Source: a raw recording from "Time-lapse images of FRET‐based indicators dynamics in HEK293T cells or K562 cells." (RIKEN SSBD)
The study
Clustered protocadherins are cell-surface adhesion proteins involved in neuronal self-recognition. Two separately transfected populations of live human HEK293T cells were mixed and imaged 24 h later to test, by FRET, protocadherin binding between cells. The collection compares original with optimized linkers, and matched with mismatched pairs.

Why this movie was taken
It is one of several recordings of this pair, with optimized linkers. Donor cells express a chimera (mouse γB2 with EC2-EC3 from γA3) carrying mTurquoise2 in EC1; acceptor cells express γB2 carrying Venus in EC5. Both lack the intracellular domain. Top panel, cyan: donor (405 nm excitation). Bottom, yellow: Venus excited directly at 515 nm, so not a FRET channel. Both show the same 27.6 x 7.2 µm field, a single confocal plane (60x). 60 frames, about 1.04 s apart, 0 to 61.1 s. Between frames 10 (9.4 s) and 11 (10.5 s), a full-power 515 nm pulse was aimed at an undrawn circle 2.8 µm wide, centred about 72% from the left and 33% from the top of each panel. In this assay, donor brightening there would indicate FRET. Images are lightly smoothed, enlarged 3x, with fixed contrast per channel and no drift or fading correction.

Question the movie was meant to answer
Does donor fluorescence in the targeted spot change after the Venus bleaching pulse, or not, for this protocadherin pair?

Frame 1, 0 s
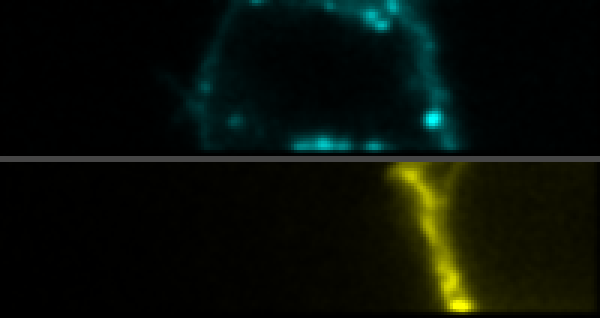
Two HEK293T cells meet here, each displaying a protocadherin designed to test recognition across their contact. Structural work shows that clustered protocadherins bind in trans as antiparallel dimers, EC1 against EC4 and EC2 against EC3, with specificity depending strongly on EC2-EC3. The donor chimera keeps γB2's EC1 and EC4 but carries γA3's EC2-EC3, so it should pair poorly with γB2. If they did bind, donor EC1 would lie near acceptor EC4-EC5, and Venus could quench mTurquoise2. Bleaching Venus would then brighten the donor; without binding, no rise is expected.

Before the pulse, mTurquoise2 outlines the donor cell around a dark interior, so much of the chimera is at or near the plasma membrane, including faint projections on the side away from the acceptor cell. Bright puncta are probably vesicles or secretory compartments, not necessarily adhesion sites. Venus-γB2 lines the shared border, with a dimmer branch that may be a membrane fold or another cell edge, and weak haze in the acceptor cell.

Both proteins overlap along the border, including the target, but overlap at light-microscope resolution does not show binding. The donor forms no continuous bright band there, and too little other acceptor membrane is in view to judge Venus enrichment.

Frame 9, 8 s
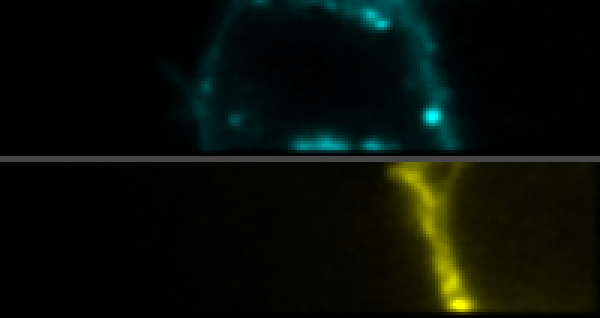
The contact holds steady before the pulse: over 8 s the donor membrane and the Venus-γB2 border keep their positions, so adhesion and cell shape are not visibly remodelling. Venus along the border dims by nearly a tenth, probably from bleaching by imaging itself, and the target shows no donor rise. This is the baseline for the test; a stable border says nothing yet about binding.

The clearest change is inside the donor cell. One mTurquoise2 punctum near the upper, contact-side corner disappears between 1 and 3 s while its two neighbours persist. It was probably a mobile vesicle that left the focal plane or the field; fusion with the membrane is possible but unsupported. The brightest punctum, lower along the contact, shifts only a little over 0.1 µm, as expected for a tethered or confined compartment. Both lie outside the target circle, but similar cargo drifting into it could change donor brightness without any FRET.

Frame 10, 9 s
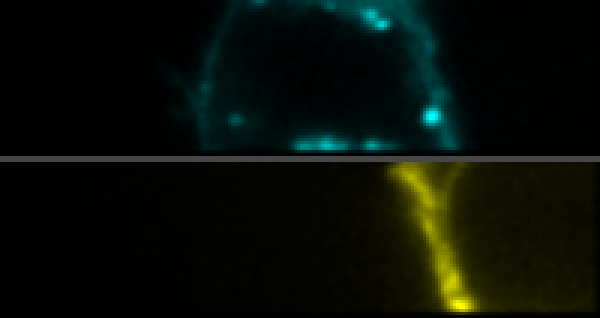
The contact does not visibly change over this second, so this last frame before the pulse serves as the immediate reference for the test. Venus-γB2 still runs unbroken through the target, and the donor membrane beside it keeps its position, with only flicker-sized differences in mTurquoise2. Any FRET present would therefore still be holding the donor down at this point.

Inside the donor cell, the brightest punctum stays next to the contact-side membrane and the paired puncta near the upper corner also stay put, all outside the target. That fits compartments that are tethered or confined on this timescale, and no cargo is seen entering the circle. With the membrane this steady from frame to frame, a sudden donor rise confined to the target after the pulse would be hard to blame on cell movement, although a small rise could still be lost in the flicker.

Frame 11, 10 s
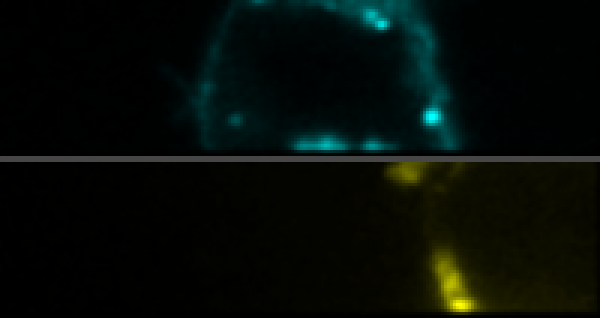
The pulse has switched off Venus on γB2 in the target, removing over 90% of the border signal and so most of the potential FRET acceptor, while presumably leaving the protein itself in the membrane. The Venus border now has a gap of a little over 3 µm, slightly longer than the circle, that also takes in the lower part of the dim branch. Bright Venus persists above and below, so the contact has not come apart, though stray pulse light dims it too.

mTurquoise2 on the facing membrane rises at once by about a tenth, well beyond its 1-2% flicker, along the targeted stretch, while donor membrane outside barely changes. Quenching would end as Venus bleaches, so the rise could be FRET release from a minor bound fraction: the chimera keeps γB2's EC1 and EC4, an interface thought to add affinity with little selectivity (PMC5001838). It is far smaller than the rises of about a quarter and a half in two matched γB2 recordings. Strong YFP-wavelength light can also raise CFP by 5-15% without any YFP (PMC3072413); whether mTurquoise2 does so here is untested. The rise therefore suggests weak trans binding at most and does not prove it.

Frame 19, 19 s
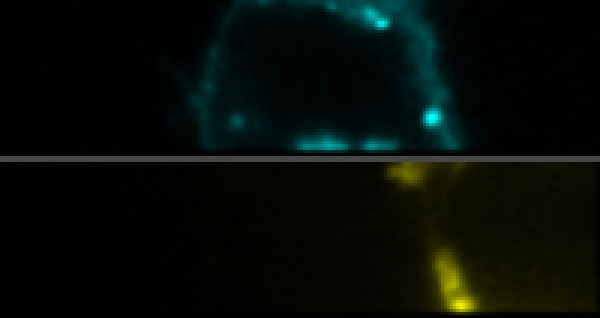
Venus-γB2 does not measurably refill the bleached stretch of border over these 9 s. The faint line across the gap holds at about 7-8% of its pre-pulse brightness, as it did just after the pulse, and the bright ends have not advanced, so most of the protein in the target still lacks a working acceptor. A freely diffusing membrane protein could have partly closed a gap this size in about 10 s, so γB2 is probably slowed, perhaps by cis or trans assembly or by crowding. γB4 lacking its intracellular domain forms ordered arrays between cells (PMC11830823), but this movie cannot identify the cause here.

The small mTurquoise2 rise in the target persists: the facing membrane averages about 7% above its baseline through 19 s, while donor membrane outside stays near baseline. The lasting gap means acceptor return is not hiding a larger increase. A maintained step fits either a minor bound fraction released from quenching or photoactivation of the donor, so strong trans binding remains unlikely.

In the donor cell, the round punctum on the lower cropped edge lengthens toward the contact from about 15 s, while the bright contact-side compartment stays confined.

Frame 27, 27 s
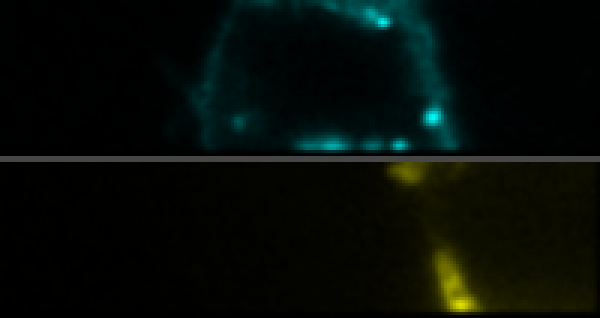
Venus-γB2 makes no recovery in the bleached border. At 17 s after the pulse only a faint trace crosses the gap, and the bright ends have not closed in. This strengthens the case for restricted γB2 exchange, though bleaching by imaging, which also dims the upper patch, could hide slow refilling. With Venus still largely absent, mTurquoise2 on the facing membrane sinks to about 3% above its pre-pulse level while other donor membrane fades to about 2% below its own. The target thus keeps a relative excess of roughly 5%, fitting weak binding at most or a non-FRET effect of the pulse.

The donor cell's clearest activity lies outside the target. Along its lower cropped edge, one elongated mTurquoise2 compartment resolves into two puncta by about 23 s. The contact-side one then brightens and moves about 0.3 µm toward the contact over 4 s, while its partner barely shifts. Either a tubular compartment is dividing or two overlapping vesicles are separating; the crop hides which. Brightening of this punctum probably reflects compaction or movement into view, not FRET release. Near the upper corner, one of the paired puncta dims by about a tenth or more, probably from defocus.

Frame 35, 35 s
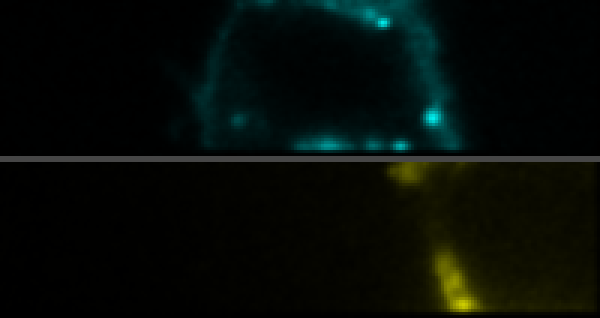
The contact stays essentially unchanged over these 8 s. Venus-γB2 still crosses the bleached stretch only as a faint trace 25 s after the pulse, and the bright border below has not advanced into it. Most γB2 on this membrane is therefore exchanging slowly, whether held by assembly, crowding or a confined membrane geometry. The remaining bright Venus dims by a further 5-10% as imaging continues to bleach it.

mTurquoise2 on the facing membrane wavers from frame to frame at about 2-3% above its pre-pulse level, while other donor membrane has faded to about 3% below its own. The small excess in the target therefore persists, and with the acceptor still mostly missing it neither grows nor gives way to a delayed, larger rise. Weak trans binding by the mismatched chimera, or pulse photoactivation, can both explain it.

In the donor cell, the punctum that had moved toward the contact has now stopped and remains separate from its partner. Its earlier movement was thus a brief displacement, probably followed by tethering or confinement, rather than continuing transport to the contact.

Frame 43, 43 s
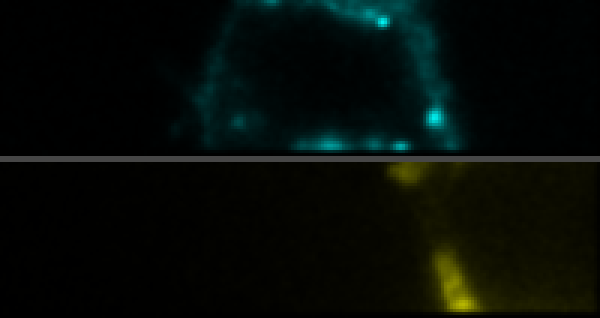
The contact holds steady. At 33 s after the pulse, Venus-γB2 crosses the bleached stretch only as a faint trace, no brighter than before, and the bright border below still ends abruptly. γB2 exchange therefore remains slow, with any small inflow hard to separate from ongoing imaging bleaching. mTurquoise2 on the facing membrane has faded back to about its pre-pulse level, but other donor membrane now sits about 5% below its own. The small relative excess in the target thus persists as the whole signal fades, which still allows only weak trans binding, or a non-FRET effect of the pulse.

In the donor cell, the brightest compartment beside the contact makes a small excursion: it moves about 0.2 µm along the membrane, away from the target, by 38-39 s, then returns over the next few seconds and ends slightly nearer the contact. This back-and-forth supports a tethered or confined compartment rather than directed transport. It stays outside the target, so it does not affect the donor reading.

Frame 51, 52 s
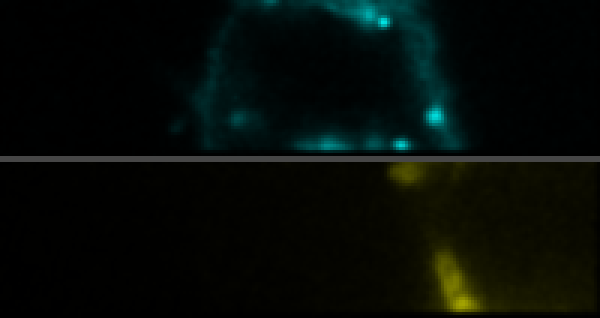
The contact remains unchanged 42 s after the pulse. Venus-γB2 has not refilled the bleached stretch: the trace across it is, if anything, fainter than at 43 s. The bright border below still ends sharply, so most γB2 is exchanging slowly, although ongoing imaging bleaching could offset a small inflow. mTurquoise2 on the facing membrane flickers about 2% below its pre-pulse level, yet other donor membrane has fallen by about 7%, so the targeted stretch still keeps a small relative excess. That continues to fit weak trans binding at most by the mismatched chimera, or pulse photoactivation.

In the donor cell, the brightest compartment stays beside the contact without another excursion. The punctum on the lower cropped edge also holds its place while brightening by about a fifth, as expected for confined cargo shifting in focus. Near the upper corner, the dimmer, spread partner of the bright punctum strengthens gradually from about 49 s and is roughly a fifth brighter by 52 s. That is probably also cargo shifting into focus, and it lies outside the target.

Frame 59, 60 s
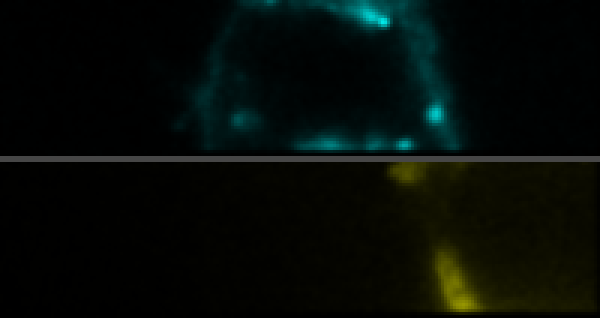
The bleached border stays open: 50 s after the pulse, Venus-γB2 crosses it only as a faint trace, and the bright border below has not advanced. Most γB2 there has thus not exchanged within the recording. mTurquoise2 on the facing membrane is now about 3% below its pre-pulse level, but donor membrane elsewhere has faded by about 10%, so a small excess remains in the target, its exact size depending on the reference because fading is uneven. The readout is therefore a small donor increase, well below the rises in two matched γB2 recordings. Weak binding by the chimera and photoactivation by the pulse both remain possible; strong trans binding is unlikely.

Near the donor cell's upper corner, the spread partner of the bright punctum grows a further fifth brighter, mostly by 53-54 s, and forms an almost continuous streak with it. The two do not clearly approach each other, so cargo coming into focus is more likely than fusion. Along the lower edge, the contact-side punctum creeps about 0.15 µm closer to the contact, so its confinement is not absolute. Both lie outside the target, and the bright contact-side compartment remains confined.

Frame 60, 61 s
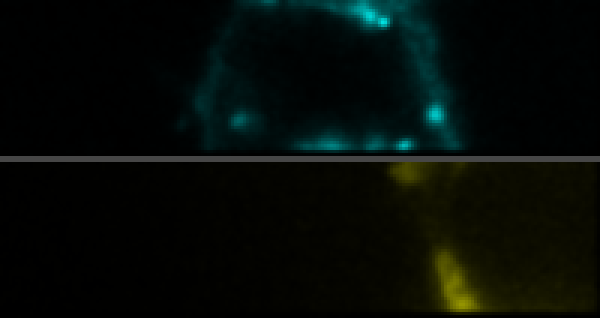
The contact does not visibly change over this last second. Venus-γB2 still crosses the bleached stretch only as a faint trace 51 s after the pulse, and mTurquoise2 on the facing membrane dips within its usual flicker while staying about 5% above what fading elsewhere in the donor membrane would predict. The recording therefore closes with a small relative donor excess in the target, consistent with weak trans binding at most by the γA3 EC2-EC3 chimera or with a non-FRET effect of the pulse.

In the donor cell, the streak near the upper corner now shows two separate bright spots, which weakens the possibility of fusion and fits two neighbouring compartments lying close together, though one frame cannot settle it. The bright contact-side compartment and the puncta along the lower cropped edge keep their places, as expected for tethered or confined cargo. The small compartment on the side away from the contact looks slightly more compact, a change no larger than flicker or a slight focus shift. All of these lie outside the target.

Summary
A donor HEK293T cell carrying the mTurquoise2 chimera meets a cell carrying Venus-γB2. In other work, clustered protocadherins bind in trans as antiparallel dimers: EC2-EC3 gives most of the specificity, while EC1-EC4 adds less selective affinity (PMC5001838). The γA3 EC2-EC3 swap should therefore weaken pairing with γB2. Binding would bring donor EC1 near acceptor EC5 and allow quenching, which Venus bleaching would relieve.

From 0 to 9.4 s the contact was steady, with both proteins along it. By 10.5 s the pulse had removed over 90% of Venus from a little over 3 µm of border, while bright γB2 remained on either side. mTurquoise2 on the facing membrane rose at once by about a tenth, then faded with the rest of the donor while keeping a small excess over donor membrane outside. A faint Venus trace crossed the gap from the start and did not grow by 61 s. Venus and donor both dimmed gradually, probably from imaging bleaching. Meanwhile donor compartments mostly stayed confined; one elongated structure resolved into two puncta by about 23 s, and one moved briefly toward the contact.

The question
Donor fluorescence in the target does change, but only slightly. The key comparison is 9.4 s with 10.5 s: Venus is lost and mTurquoise2 rises by about 10% against 1-2% flicker, along the targeted stretch. It averages about 7% above baseline to 19 s, with membrane outside near baseline. Later both fade, leaving a relative excess of roughly 5-8%, or nearer 3% against the slowest-fading reference membrane. The Venus gap persists, so rapid acceptor return is not hiding a larger rise.

The movie answers partly. Two matched γB2 recordings measured the same way rise by about a quarter and a half, so strong trans binding by the chimera is unlikely here. Two other recordings of this mismatched pair also show small early rises of about 3-9% against membrane outside, though the contact moved in one. A weakly bound fraction could explain this, but so could the pulse itself: YFP-wavelength light raised CFP by 5-15% without YFP, and bleached YFP can sometimes turn CFP-like (PMC3072413). Donor-only and acceptor-only cells given the same pulse are needed.

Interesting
1. γB2 exchanges slowly at the border: the gap remains 51 s after the pulse. Because the intracellular domain is missing, cytoskeletal anchoring through it cannot explain this; extracellular cis or trans assembly, crowding or membrane geometry might. γB4 without its intracellular domain forms ordered arrays between cells (PMC11830823), but whether γB2 does so here is unknown. The lack of refilling is fairly certain, its cause is not. FRAP at contact and free membrane, with cis- or trans-interface mutants and correction for imaging bleaching, would test it.

2. Donor compartments are mostly confined, with brief movements: one punctum shifts about 0.3 µm toward the contact around 23-27 s and about 0.15 µm more after 52 s, and the brightest makes a return excursion near 38-39 s. They could be tethered endosomes or secretory cargo. The movements are clear, the identities unknown. Rab or LAMP1 markers and microtubule or actin drugs would help.

3. Faint chimera-bearing projections on the donor's free side change in visibility, with a small spot beside them from about 20 s that is sharpest near 50-52 s. They may be filopodia or retraction fibres; focus shifts could also explain the change, so confidence is low. Fast z-stacks with an actin marker would test this.

